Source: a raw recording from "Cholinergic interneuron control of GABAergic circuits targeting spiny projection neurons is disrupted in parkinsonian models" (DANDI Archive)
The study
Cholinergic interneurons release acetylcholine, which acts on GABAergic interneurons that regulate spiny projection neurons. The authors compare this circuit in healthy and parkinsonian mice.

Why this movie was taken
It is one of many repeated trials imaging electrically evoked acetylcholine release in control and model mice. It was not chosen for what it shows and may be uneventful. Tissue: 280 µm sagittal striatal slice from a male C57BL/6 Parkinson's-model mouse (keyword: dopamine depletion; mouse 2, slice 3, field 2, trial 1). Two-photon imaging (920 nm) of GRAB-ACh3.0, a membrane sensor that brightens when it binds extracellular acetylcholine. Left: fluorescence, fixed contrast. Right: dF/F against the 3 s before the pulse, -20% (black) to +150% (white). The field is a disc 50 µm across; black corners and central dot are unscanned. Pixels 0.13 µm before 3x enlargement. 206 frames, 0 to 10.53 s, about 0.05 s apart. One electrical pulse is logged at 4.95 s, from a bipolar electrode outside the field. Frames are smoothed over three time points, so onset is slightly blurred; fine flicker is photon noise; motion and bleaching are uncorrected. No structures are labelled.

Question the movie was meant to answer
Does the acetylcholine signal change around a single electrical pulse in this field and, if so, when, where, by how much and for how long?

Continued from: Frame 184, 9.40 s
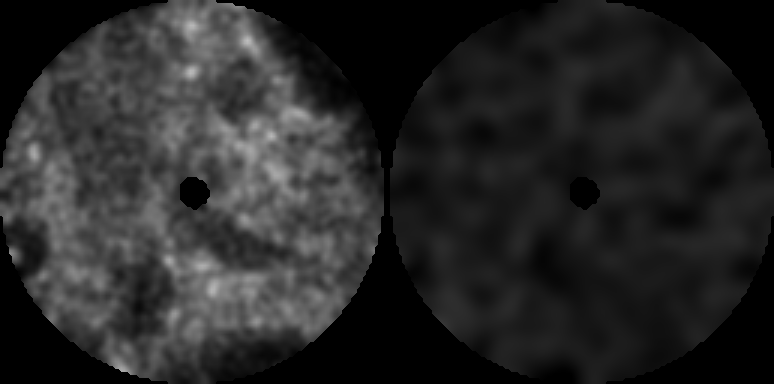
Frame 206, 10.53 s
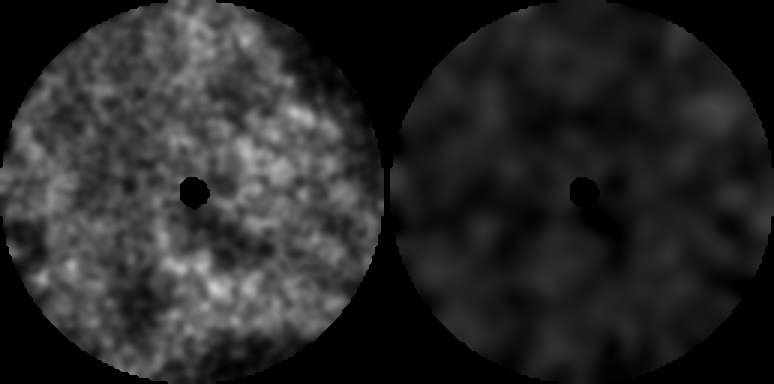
Acetylcholine on these membranes stays at about its resting level to the end of the recording, 5.6 s after the pulse. GRAB-ACh3.0 dF/F remains about 3% below the pre-pulse reference, as steady bleaching would leave it. The stronger patchiness in the last frame, including a low in the sensor-poor gap beside the scan centre and a faint high near one margin, appears abruptly without a shared rise or dip. It is probably noise, because smoothing has fewer scans to average at the end.

For this trial, then, one pulse evoked one field-wide response: it began with the pulse within timing limits, peaked at a typical 57% about 0.1 s later, halved over the next 0.19 s, was down to a tenth by 0.75 s and left only a few percent at 1.1 s. A brief synchronous volley from many cholinergic varicosities, followed by hydrolysis, diffusion and sensor unbinding, explains most of that course; a small slow tail and a slower-fading margin remain open. Whether dopamine depletion altered its size or duration needs control slices and repeated trials.

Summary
Striatal cholinergic interneurons release acetylcholine from dense axonal arbors, and acetylcholinesterase removes it within milliseconds. GRAB-ACh3.0 on nearby membranes reports the transmitter that reaches them, but unbinds more slowly than the enzyme works. From 0 to about 4.8 s acetylcholine showed no synchronous event, only a slow drift of about 0.5% per second that is probably bleaching; tonic release would be hidden in this baseline. Around the pulse logged at 4.95 s, many cholinergic axons probably fired together. The sensor brightened first across the central neuropil (4.88-4.93 s), then across nearly the whole field by 4.98 s, an order shared with other fields of the study and better explained by scan timing and smoothing than by spreading transmitter. The response peaked near 5.03 s at a typical 57% dF/F, with patches near 80%, declined everywhere from 5.09 s, and had halved by about 5.22 s. Its early decay had a time constant near 0.25 s, followed by a smaller, slower tail; sensor unbinding and acetylcholine clearance probably both shape it. By 5.70 s 5-6% dF/F remained, and by 6.06 s about 2%. No second release followed through 10.53 s, and the late sag to about -3% matches the pre-pulse drift, so no clear undershoot did either.

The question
Yes: this movie clearly shows an acetylcholine signal change around the pulse. It appears at 4.88-4.93 s, within timing limits of the logged pulse, and covers nearly all sensor-bearing neuropil by 4.98 s, with weaker change in sensor-poor areas. It peaks near 57% dF/F (middle half of the neuropil 47-65%) at 5.03 s, is half that at about 5.22 s, a tenth at 5.70 s and close to baseline by 6.06 s. The question is answered only partly for exact onset, release sites and the lifetime of free acetylcholine, because of smoothing, scan order and sensor kinetics. One trial cannot show an effect of dopamine depletion.

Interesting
1. Neuropil toward one margin faded more slowly, halving in 0.23 s against 0.18 s around the rest of the rim, and was still nearly twice the field level at 5.55 s. A baseline difference would scale the response without slowing it, so clearance may be slower or release longer there. I am fairly confident of the difference in this trial, not of its cause. Repeated trials with acetylcholinesterase partly blocked would test whether the difference disappears.

2. The decay is not set by the sensor alone. Two trials from one control field halved in about 0.14 s, against 0.19 s here and 0.18-0.24 s in three other parkinsonian fields, and blocking acetylcholinesterase lengthens this sensor's signal in other striatal slices (PMC13449880). Slower clearance or longer release in the model is one explanation; field differences are another, and confidence is low with one control field. Many control and model fields matched for peak size, with enzyme activity measured, would decide.

3. No field-wide undershoot below the bleaching trend followed the response. Dopamine loss could weaken a post-activation pause, but sensor decay, noise or low resting acetylcholine could conceal one; confidence is low. Cell-attached recordings of cholinergic interneurons during imaging, in control and depleted slices, with muscarinic block to measure resting sensor occupancy, would help.

